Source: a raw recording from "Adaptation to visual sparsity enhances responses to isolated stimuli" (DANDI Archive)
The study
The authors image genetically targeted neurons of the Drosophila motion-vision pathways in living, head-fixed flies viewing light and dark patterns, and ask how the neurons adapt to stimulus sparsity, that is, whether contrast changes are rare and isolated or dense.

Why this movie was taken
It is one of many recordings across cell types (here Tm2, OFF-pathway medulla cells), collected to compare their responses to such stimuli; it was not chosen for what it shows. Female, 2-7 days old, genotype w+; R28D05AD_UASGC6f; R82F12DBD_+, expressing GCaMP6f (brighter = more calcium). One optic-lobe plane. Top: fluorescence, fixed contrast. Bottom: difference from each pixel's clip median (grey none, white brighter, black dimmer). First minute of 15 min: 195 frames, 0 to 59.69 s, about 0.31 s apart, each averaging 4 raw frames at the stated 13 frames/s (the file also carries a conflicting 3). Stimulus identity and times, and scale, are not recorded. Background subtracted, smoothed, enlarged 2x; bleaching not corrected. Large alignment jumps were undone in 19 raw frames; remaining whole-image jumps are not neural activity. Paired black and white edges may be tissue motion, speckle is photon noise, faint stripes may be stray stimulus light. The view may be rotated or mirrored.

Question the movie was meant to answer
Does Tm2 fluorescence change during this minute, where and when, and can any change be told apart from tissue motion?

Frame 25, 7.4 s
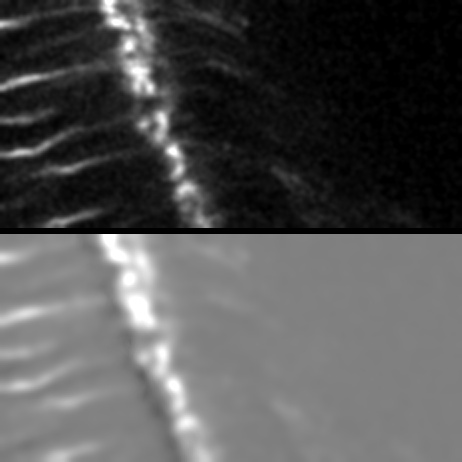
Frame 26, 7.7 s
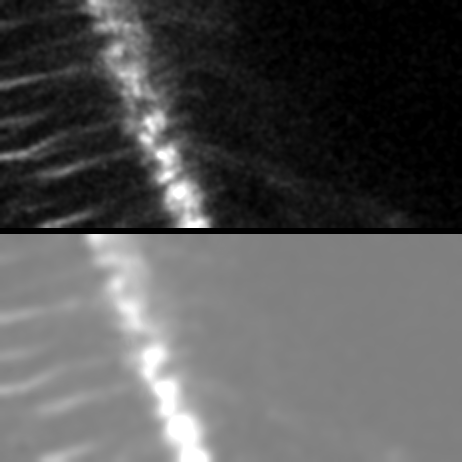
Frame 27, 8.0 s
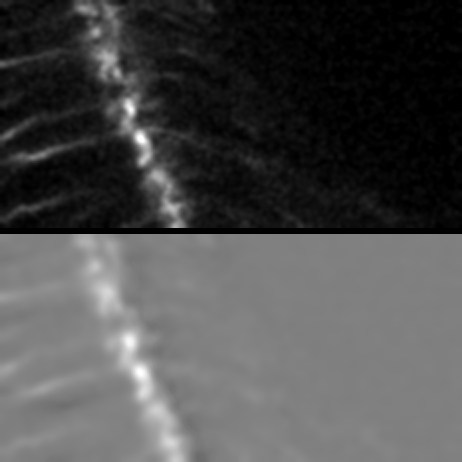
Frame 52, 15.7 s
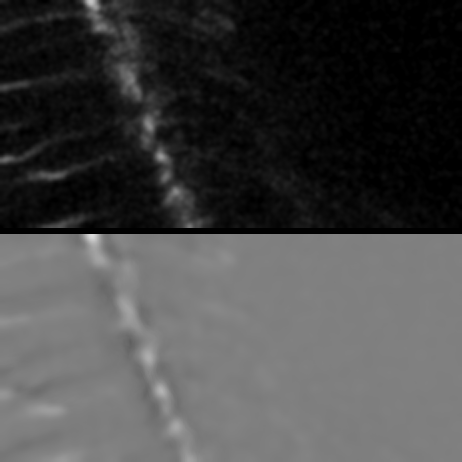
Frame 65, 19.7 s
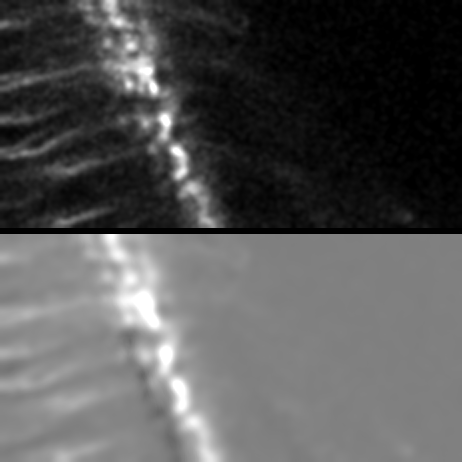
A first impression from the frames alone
The surge rhythm is a 12 s cycle with alternating short and long gaps, not an even 6 s beat. The first clear brightening falls at about 7.4, 13.2, 19.7, 25.2, 32.0, 37.5, 44.0, 49.5 and 56.0 s. The gap from a far-end-favoured surge to a hooked-bead-end surge is about 5.5 to 5.8 s, and the return gap about 6.5 to 6.8 s, four times each. The full cycle is near 12.2 s. Peak times alternate the same way but less strongly (19, 20, 19, 21, 19, 20, 19, 21 frames). Alternating gaps are expected if a stimulus passes these columns in each direction and their receptive fields lie off the middle of its path. That would give position information from timing alone, without the stimulus log. Onsets are known only to one frame (0.31 s), so the difference is two to four frames and partly reflects how onset is judged. Timings are from the frames; the receptive-field reading is inference.

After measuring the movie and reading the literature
Surge timing suggests a stimulus sweeping both ways
In 3 of 3 recordings that show the beat, fly visual neurons flare about every 6 s with alternating short and long gaps, and the order along the tissue reverses at each flare, as expected if a visual pattern sweeps first one way and then back.

What cannot be tested comes first. There is no stimulus log and no 13 frames/s data, so a moving stimulus is inferred, and one independent prediction, a 12.2 s period in direction-selective T4/T5 cells, found no support in a movie whose protocol may differ.

Tm2 neurons repeat in every column of the optic lobe, and neighbouring columns look at neighbouring points in space. Anything sweeping across the fly's view should light up the layer in order, and a sweep back should reverse it.

The nine surges are real and unevenly spaced: four short gaps of 5.86 +/- 0.09 s and four long ones of 6.35 +/- 0.14 s, in a 12.17 s cycle. The reader overstated the difference. Simulated even surges sampled the same way give an alternation below 0.031 s in 95% of runs; the movie gives 0.12 s.

Position decides between explanations. Along the layer the alternation grows from 0.04 to 0.27 s, and the order of onset reverses from one surge to the next. The other Tm2 fly (0.16 to 0.49 s) and the Mi1 fly (0.01 to 0.45 s) do the same. In all, 27 of 27 surges in three flies have the expected order. An unequal clock driving all columns together cannot do this.

Processing could not easily have made it. Four-frame averaging limits timing, and most delays are about one frame or less, so they rest on fits. Yet the gradient survives registration and removal of saturated pixels, and synchronous simulated bins of unequal amplitude give at most 0.029 s. The one-minute excerpt gives only four cycles. Undone alignment jumps and the remaining shifts, up to 29 pixels sideways at a surge, are a caution.

Some measurements fit less well. In the main movie odd surges cross more quickly than even ones, unexplained; its neurites alternate less than the layer. Three of five other movies lack the beat, with unknown stimuli.

So the reader is partly right: timing carries relative position. That the fields lie off the middle of the path is not shown, because a constant launch asymmetry would look the same.

Surges may also come in pairs, shifted oppositely in Mi1 and Tm2, as light and dark bars would do. This is clear in one Mi1 fly, weak in two Tm2 flies, and post hoc.

The nearest opened paper, PMC8967382, already states that these columns form a retinotopic map. The source paper was not readable. What remains is ordinary retinotopy read through an unlogged stimulus, useful for recovering stimulus order from raw files.

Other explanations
1. Even beat plus sampling or onset-judging error: rejected in 3 of 3 movies; null limit 0.031 s vs 0.12, 0.30-0.31 and 0.13-0.14 s. About 1%.
2. Unequal stimulus clock with a full-field stimulus, as sole cause: cannot reverse order in 27 of 27 surges. About 2%; as an added constant offset, about 25%.
3. Tissue motion, saturation or row scanning: gradient survives registration and removal of saturated pixels; scanning takes at most 0.077 s and cannot change sign. Against complacency: shifts at surges reach 10 px along y and 29 px along x in the main movie. About 2%.
4. Amplitude differences between ends creating false delays: simulated, at most 0.029 s. About 1%.
5. Two alternating stimuli of different shape that reach the two ends at different latency without moving: untested; the unequal odd and even delays in the main movie leave it room, the nearly equal ones in Mi1 (0.42-0.47 vs 0.39-0.47 s) speak against it. About 5%.
6. Internally generated wave: surges agree across 3 flies to a few tenths of a second from recording start. Under 1%.

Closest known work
Nearest opened: PMC8967382 (passages): about 800 repeating columns form a retinotopic map; responses to moving ON edges. Same: the map invoked here. Differs: luminance question, trial averages, no use of opposite-direction timing. Left as new: only its application to this unlogged recording.
PMC8371135 (passages opened): maps Tm9 OFF receptive fields (about 6.9 degrees) with flickering bars at fixed places. Same: local fields of OFF-pathway neurons by calcium imaging. Differs: no sweeps, no timing.
PMC10673857 (passages opened): moving ON/OFF edges and colour; not close.
PMC6123681 (search abstract only, not opened): light versus dark moving-bar latency in humans and cats; bears only on the paired pattern.
Searches 11, 14, 20, 21 returned nothing giving this result; the collection is limited. Using opposite sweeps to separate position from delay is established mapping logic (general knowledge, not an opened source).

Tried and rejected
Half-rise interpolation by bin is compressed to x.5 frames when the rise takes under one frame; replaced by a frame-averaged transient fit. T4/T5 12.2 s period: no support. Late Tm2 and L3 movies: autocorrelation about -0.3 at 20 frames, no beat; the same measure finds it in the main (0.52) and, weakly, rec_16123919 (0.11 at 20, 0.56 at 40 frames) movies. Main neurites alternate less than the layer (0.051 s); rec_16123919 neurites 0.239 s. The reader's 'far-end' and 'hooked-bead-end' labels were not tested bead by bead; amplitudes by bin agree only partly (surge 1, though odd, was strongest at the bottom). A check stopped with an error after its main results; rerun as a check.

